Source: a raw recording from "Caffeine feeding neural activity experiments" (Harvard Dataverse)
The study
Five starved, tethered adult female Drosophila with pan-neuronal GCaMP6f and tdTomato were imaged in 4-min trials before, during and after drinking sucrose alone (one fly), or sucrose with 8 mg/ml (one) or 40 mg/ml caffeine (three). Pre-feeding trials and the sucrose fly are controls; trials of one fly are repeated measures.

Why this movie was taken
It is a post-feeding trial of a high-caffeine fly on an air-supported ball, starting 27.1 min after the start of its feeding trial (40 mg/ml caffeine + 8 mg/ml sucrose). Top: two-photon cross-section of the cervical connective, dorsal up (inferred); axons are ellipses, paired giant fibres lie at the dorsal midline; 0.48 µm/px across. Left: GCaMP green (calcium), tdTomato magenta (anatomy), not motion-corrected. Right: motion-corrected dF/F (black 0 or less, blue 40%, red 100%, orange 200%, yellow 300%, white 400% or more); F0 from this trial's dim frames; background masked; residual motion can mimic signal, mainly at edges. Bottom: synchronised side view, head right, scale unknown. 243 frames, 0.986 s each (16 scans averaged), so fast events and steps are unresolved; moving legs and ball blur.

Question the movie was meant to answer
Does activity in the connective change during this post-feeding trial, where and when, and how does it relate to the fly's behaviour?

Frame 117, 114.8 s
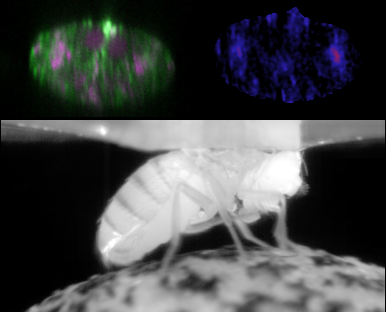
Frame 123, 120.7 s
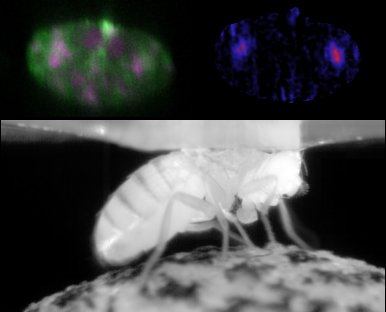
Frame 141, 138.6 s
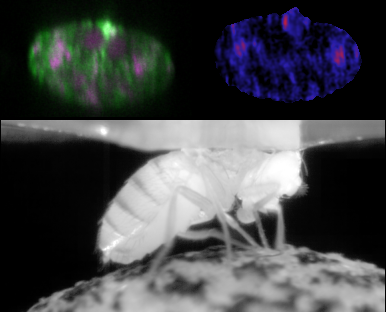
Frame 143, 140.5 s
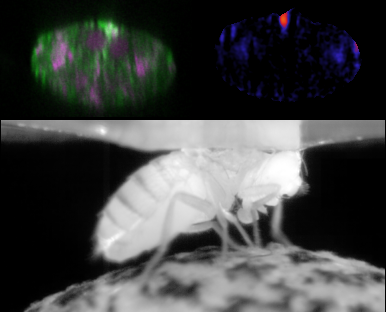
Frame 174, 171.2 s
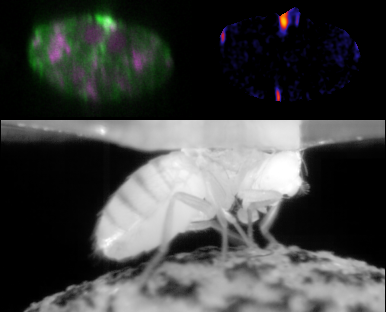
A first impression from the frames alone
A sparse surface-axon ensemble fires in slow, growing bouts as the fly becomes quiet. Seen: compact rim spots flicker at 47.5, 78.2 and 104.9 s, then recur in bouts lasting seconds from 110.8 s. The dorsal peak goes from just over 100% to more than 350% by 232.6 s, often with a nearly dark interior, and declines smoothly over about 3 s as the legs gather at 233.6-236.5 s. Known: rest-encoding descending axons have been reported beside the giant fibres and at the lateral extremes [PMC9605690]. Inference: these could be rest axons. The superficial position, slow irregular bursts and post-meal setting also fit peptidergic or aminergic axons that release at the nerve surface and report gut, water or nutrient state. The notes do not explain the growth across the trial.

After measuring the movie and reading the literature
Few synchronised surface axons start bursting together
In one four-minute recording of one fly, about half an hour after it drank concentrated caffeine and while it was becoming still, a few spots at the surface of its neck cord lit up together again and again while most other fibres did not join in; why they started is unknown.

The first reader saw something real, in one trial of one fly. Of 22 peaks at the dorsal midline spot, the left edge co-fires in 22, the right edge in 21 and the dorsal right spot in 18; all three join in 17, against chance rates of 0.15-0.22 each. My own registration of the raw green panel gives 22, 20 and 19. Three flickers precede 108 s; bouts become frequent near 121 s. The interior stays low.

The evidence against a wider claim comes first. This fly's other trials and the sucrose fly were not available. Quiet and bursting each begin once, so the whole-trial association (41 of 109 quiet frames bright against 6 of 134 moving) could be coincidence of two slow changes. Within the burst period the association is not significant (41 of 99 against 5 of 21, p 0.19), and 27 quiet frames there are dark. No measured movement predicts bout timing, but one-second side views cannot establish that timing is internal.

Could processing make this? Displacement does not follow the bouts, and the anatomical image is unchanged (r 0.9996). The red channel does rise at the dorsal spot (r 0.97), a stated refutation; its similar ratio to green at four spots (0.10-0.13) suggests leak, which is inference. The dim-frame F0 inflates percentages because the spots are silent early, but raw green shows the same events. Averaging 16 scans could hide sub-second order, so zero lag means within a second. Masking cuts the rim spots, so their sizes are uncertain.

Growth is mixed: peak heights have no significant trend, yet means rise from 0.71 to 1.15, the last bout is longest and the dim level rises. The ventral spot joins only 9 of 22 peaks, so it is largely separate. Decay of 1.3-2.3 s is no evidence for peptide release.

The nearest paper opened, PMC9605690, reports rest-encoding descending axons at similar sites, variable between animals. The low-caffeine fly unfed shows none in 129 quiet frames, but after feeding its largest dorsal-spot burst overlaps a stop. Fly 3 has sparse synchronous rim bursts unfed (9 peaks), so bursting as such needs no meal or caffeine. The source paper's late caffeine waves start dorsomedially after 29 min; this onset is close in time, so an early stage is possible.

What is left as new is counted synchrony and intermittency in one fly. Cause, cell type and direction of signalling are untested.

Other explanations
1. Rest-encoding descending axons (PMC9605690). For: same rough sites. Also for: in the low-caffeine fly after feeding, the largest burst of a dorsal spot (2.09 at 229 s) overlaps a stop, starting about one frame before it. Against: (b) above; 27 dark quiet frames after 121 s; 129 quiet frames of the low-caffeine fly unfed give no rest-positive spot (max rest minus move 0.12). The last is another fly, and rest sites vary between animals. About 0.3.
2. Early stage of the published late caffeine waves. For: waves appear more than 29 min after high caffeine, start dorsomedially, rigid pose; bursts become frequent about 29.1 min after feeding-trial start (27.1 min plus 121 s). Against: spots synchronous and sparse, interior not recruited; fly 3 at 29 min lacks it. One-second bins cannot exclude a sub-second sequence. About 0.3.
3. Sporadic surface-axon bursting that needs neither meal nor drug. For: fly 3 unfed (9 peaks). Against: different sites, no switch-on seen. About 0.3.
4. Unresolved movement, grooming, gut or proboscis signal. For: small hindleg movements continue. Against: no time-locking at 1 s. About 0.15.
5. Motion, focus or channel artefact. For: red co-change. Against: checks above. About 0.05.
6. Moving non-neural tissue at the dorsal hump. Against: 22/22 co-firing with the left edge, no displacement. Under 0.05.
These overlap and need not sum to 1.

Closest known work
- Nearest: PMC9605690 (opened). Same: rest-encoding descending axons near giant fibres and at lateral extremities, in less consistent locations across animals. Differs: brain-only driver; passages read do not report synchronous intermittent bouts. Left as new: only the counted synchrony (17/22 to 22/22 peaks) and the intermittency, in one fly.
- PMC9411199 (opened; source). Same: preparation, dose, time, quiet fly. Differs: global sequential wave.
- PMC10076225 (opened): ascending neurons encoding rest and proboscis extension. Differs: sparse lines, no such bouts in passages read.
- PMC4393157 (not opened; abstract): dopaminergic descending neurons follow leg movements. Differs: movement-related.
- PMC12222017 (opened): neck connectome; passages give no surface position to match.

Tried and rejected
- Displacement and image change: rejected.
- Red co-change as motion: not supported, similar leak slope.
- Peak-height growth: no significant trend, but means, last bout length and dim level rise.
- Rest link within the burst period: not significant, p 0.19.
- Internal timing, claimed in my first draft: withdrawn as untested.
- Time-locking to body motion: none after detrending. The ball-motion measure does detect walking signals in the low-caffeine fly unfed (r up to 0.85).
- Fly 3 bursts relative to slowing: unfed, the 4 largest of 9 peaks fall near slower moments (lowest ball-motion percentile within 2 frames 0.12-0.18; null median 0.24); after caffeine, mixed (0.02-0.55; null 0.14). Not formally tested; a weak link to pauses is possible.
- Rest-positive spots elsewhere: none in 129 quiet frames (low-caffeine fly unfed) or 12 (fly 3 unfed); the two post-feeding movies had no frames passing the criterion, though the low-caffeine one has a brief stop.
- Literature on peptidergic or aminergic post-meal bursts: searches 23, 24, 26, 27, 32, 33, no match.

